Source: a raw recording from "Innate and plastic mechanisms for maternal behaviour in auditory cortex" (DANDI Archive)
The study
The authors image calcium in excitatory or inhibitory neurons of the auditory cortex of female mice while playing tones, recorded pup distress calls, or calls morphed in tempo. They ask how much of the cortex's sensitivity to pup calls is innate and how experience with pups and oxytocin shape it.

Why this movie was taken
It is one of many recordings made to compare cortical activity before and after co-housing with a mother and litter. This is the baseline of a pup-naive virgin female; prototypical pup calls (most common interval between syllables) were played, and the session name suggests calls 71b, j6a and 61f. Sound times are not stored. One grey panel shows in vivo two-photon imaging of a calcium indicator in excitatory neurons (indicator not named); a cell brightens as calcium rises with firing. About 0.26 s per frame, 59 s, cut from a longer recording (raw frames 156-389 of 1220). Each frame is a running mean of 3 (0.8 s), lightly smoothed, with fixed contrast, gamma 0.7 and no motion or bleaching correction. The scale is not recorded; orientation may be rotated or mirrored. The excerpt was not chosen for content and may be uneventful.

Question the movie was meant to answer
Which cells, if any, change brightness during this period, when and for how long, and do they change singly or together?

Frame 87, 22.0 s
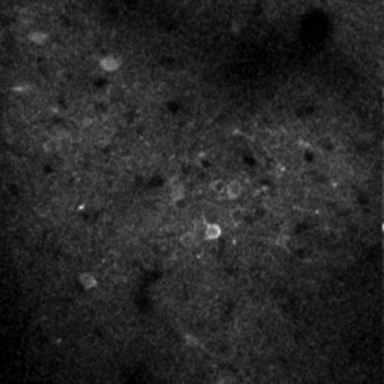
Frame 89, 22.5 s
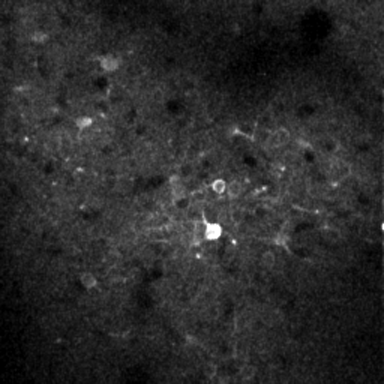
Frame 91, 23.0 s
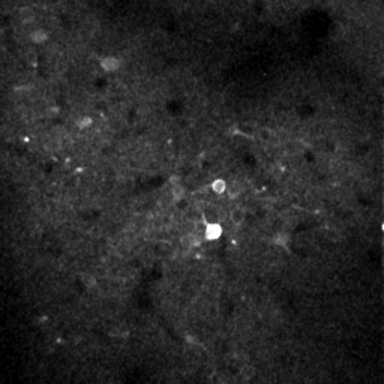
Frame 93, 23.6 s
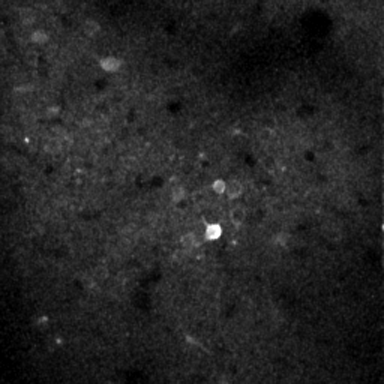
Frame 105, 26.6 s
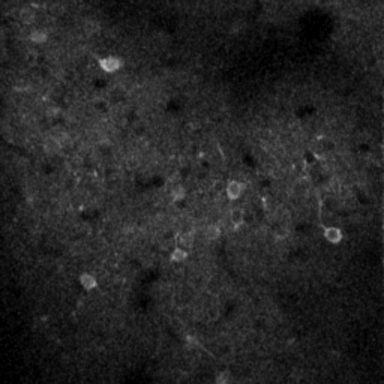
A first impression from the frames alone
The same excitatory ensemble ignites twice, 30.7 s apart, in a pup-naive female. Seen: at 22.0-22.5 s and 52.7-53.3 s the central ring cell, small ring cell, branched cell, fine neurites, faint distant rings and neuropil brighten together, while vessel shadows and dark gaps stay fixed. Most cells outside the group do not join. Inference: the earlier note reports a 10.2 s rhythm of this ring cell in another recording of the mouse. Three such intervals fit this spacing, so an ensemble selective for one of three rotating calls is possible. Two events cannot exclude spontaneous recurrence.

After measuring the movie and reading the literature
Same cortical cells flare twice, three sound-slots apart
In the auditory cortex of one mouse with no pup experience, 43 of 44 measured spots lit up at both of two moments 30.7 seconds apart, which fits a repeated sound such as one pup cry coming round again, although the sound times needed to prove this are missing.

The cause is untested: no sound times were available, and the main movie alone shows no trial clock (0 of 44 regions phase-locked). What is seen is two events in one movie of one naive female. A set of cells, neurites and surrounding neuropil brightens abruptly, decays over one to a few seconds, and does so again 30.7 s later. The two rise maps correlate at 0.74, the best match in the movie. Of 44 regions rising at either event, 43 rise at both, with onsets 119.85 frames apart (IQR 119.63-119.99). At a stricter cut 42 and 41 of 44 rise at those slots and 0 of 44 at four others. Some nearby somata keep their own time courses and the vessel shadow is flat. The repeats are not copies: amplitudes are uncorrelated across regions, and the central ring's equal heights are display clipping.

Processing does not explain it. The three-frame running mean can smear an onset by about a frame but cannot create a spacing of 120 or a spatial match. Fixed contrast clips peaks only. Drift begins after event two. The excerpt is the real limit: it holds six slots.

Is it sound? In another recording of the same field, with tempo morphs, 26 of the same 44 regions are locked to 40 frames (10.24 s), all with peak rise at phase 3-5 from recording start. The main onsets are at phase 3. This set was defined without reference to that movie. Against it, the mixed-call movie shows 0 of 44 at similar noise, the central ring's morph onsets vary from phase 5 to 16, and no clock appears consistently in other mice. I put sound drive at about 85%.

Is it one call of three? The session name has three apparent codes, all listed prototypes, and 1220 = 20 + 30 x 40. The set answers slots three and six of six. But that spacing has 20% chance given two responses, and no repeating pattern marks the other calls. About 55%.

It is not a fixed unit: at most 16 of 44 regions rise strongly in any scored morph slot.

The nearest paper opened, PMC5830453, has pup-call responses in naive and mother mice, with neurons responding similarly to all pup calls. The source abstract already reports narrow excitatory sensitivity to prototypes in naive virgins; the paper could not be opened. All 1220 frames plus the call order would decide: strict rotation predicts ten returns, 120 frames apart.

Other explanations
The percentages below overlap where marked and need not sum to 100.
- Spontaneous population burst (about 12%). For: 2 events, no sound log, no clock in the main movie alone, silence in the mixed-call movie (0 of 44). Against: spacing of 3 x 40 frames within 0.2 frame; phase 3 matches the phase 3-5 clock of another file.
- Unreliable response to every call (about 30%, within the sound-evoked reading). For: 2 of 6 slots; spacing three apart has 20% chance; in the morph movie individual cells skip or delay in some slots (central ring rises detected in 5 slots at phases 10, 15, 5, 5, 16). Against: 42 and 41 of 44 regions at two slots and 0 of 44 at four.
- Arousal or movement locked to trial start (about 5%, untested: no behaviour recorded). For: neuropil rises too. Against: sub-pixel shifts at both events; the drift from frame 217 does not evoke the pattern.
- Focus, laser or display artefact (below 1%). Against: vessel shadow and independently active cells do not follow.
- Fixed unit that always fires together (about 5%). Against: in the morph movie 26 of 44 regions are locked and at most 16 of 44 rise strongly in any slot; small ring, upper-left and capped somata contribute little.

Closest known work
Nearest: PMC5830453 (passages opened). Same: pup-call responses of auditory cortex neurons in naive and mother females. Differs: patch recordings; it reports that neurons respond similarly to all pup calls, which goes against a one-call reading. Left as new: only the single-trial picture of a local set recruited twice, largely the same, and partly by tempo morphs, in one mouse.
- PMC4697675 (whole abstract opened): local populations in mouse auditory cortex fall into a few discrete states for brief complex sounds. Same: all-or-none local pattern. Differs: model, generic sounds.
- PMC12685297 (passages opened): repeats of the same sound activate differing ensembles. Same: sparse two-photon ensembles. Differs: tones and holography; here 43 of 44 regions repeat, though with uncorrelated amplitudes.
- PMC8387235 (passages opened): pup-call responses in virgin auditory cortex rise with co-housing. Differs: photometry and units.
- PMC11538960 (search abstract only): two-photon responses to vocalization syllables in young mice.

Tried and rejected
- Repeating patterns for two other calls: slot pairs 7 and 127, 47 and 167 correlate 0.05 and 0.02, within null.
- Slot 167 is slightly raised: 0.73% of pixels, between the quiet 95th and 99th percentiles (0.63, 0.81), and its map correlates 0.11 and 0.09 with the events, near the null 95th percentile of 0.11. But 0 of 44 regions exceed 0.3 dF/F and the mean of 0.025 is below the quiet 90th percentile. Not a return.
- Phase lock within the main movie and in the mixed-call movie: 0 of 44 each. Weak rises in small ring and capped soma in the mixed movie near phases 6-9.
- 40-frame clock in other mice: no consistent peak.
- My first phase-lock test used three cells picked after seeing their traces; replaced by the 44-region test in a check.
- Pair at frames 116 and 156, also 40 apart (r = 0.35): includes the bright upper soma's own bursts, which are display-clipped, and lies at phase 32, off the ensemble's clock. Not explained further.

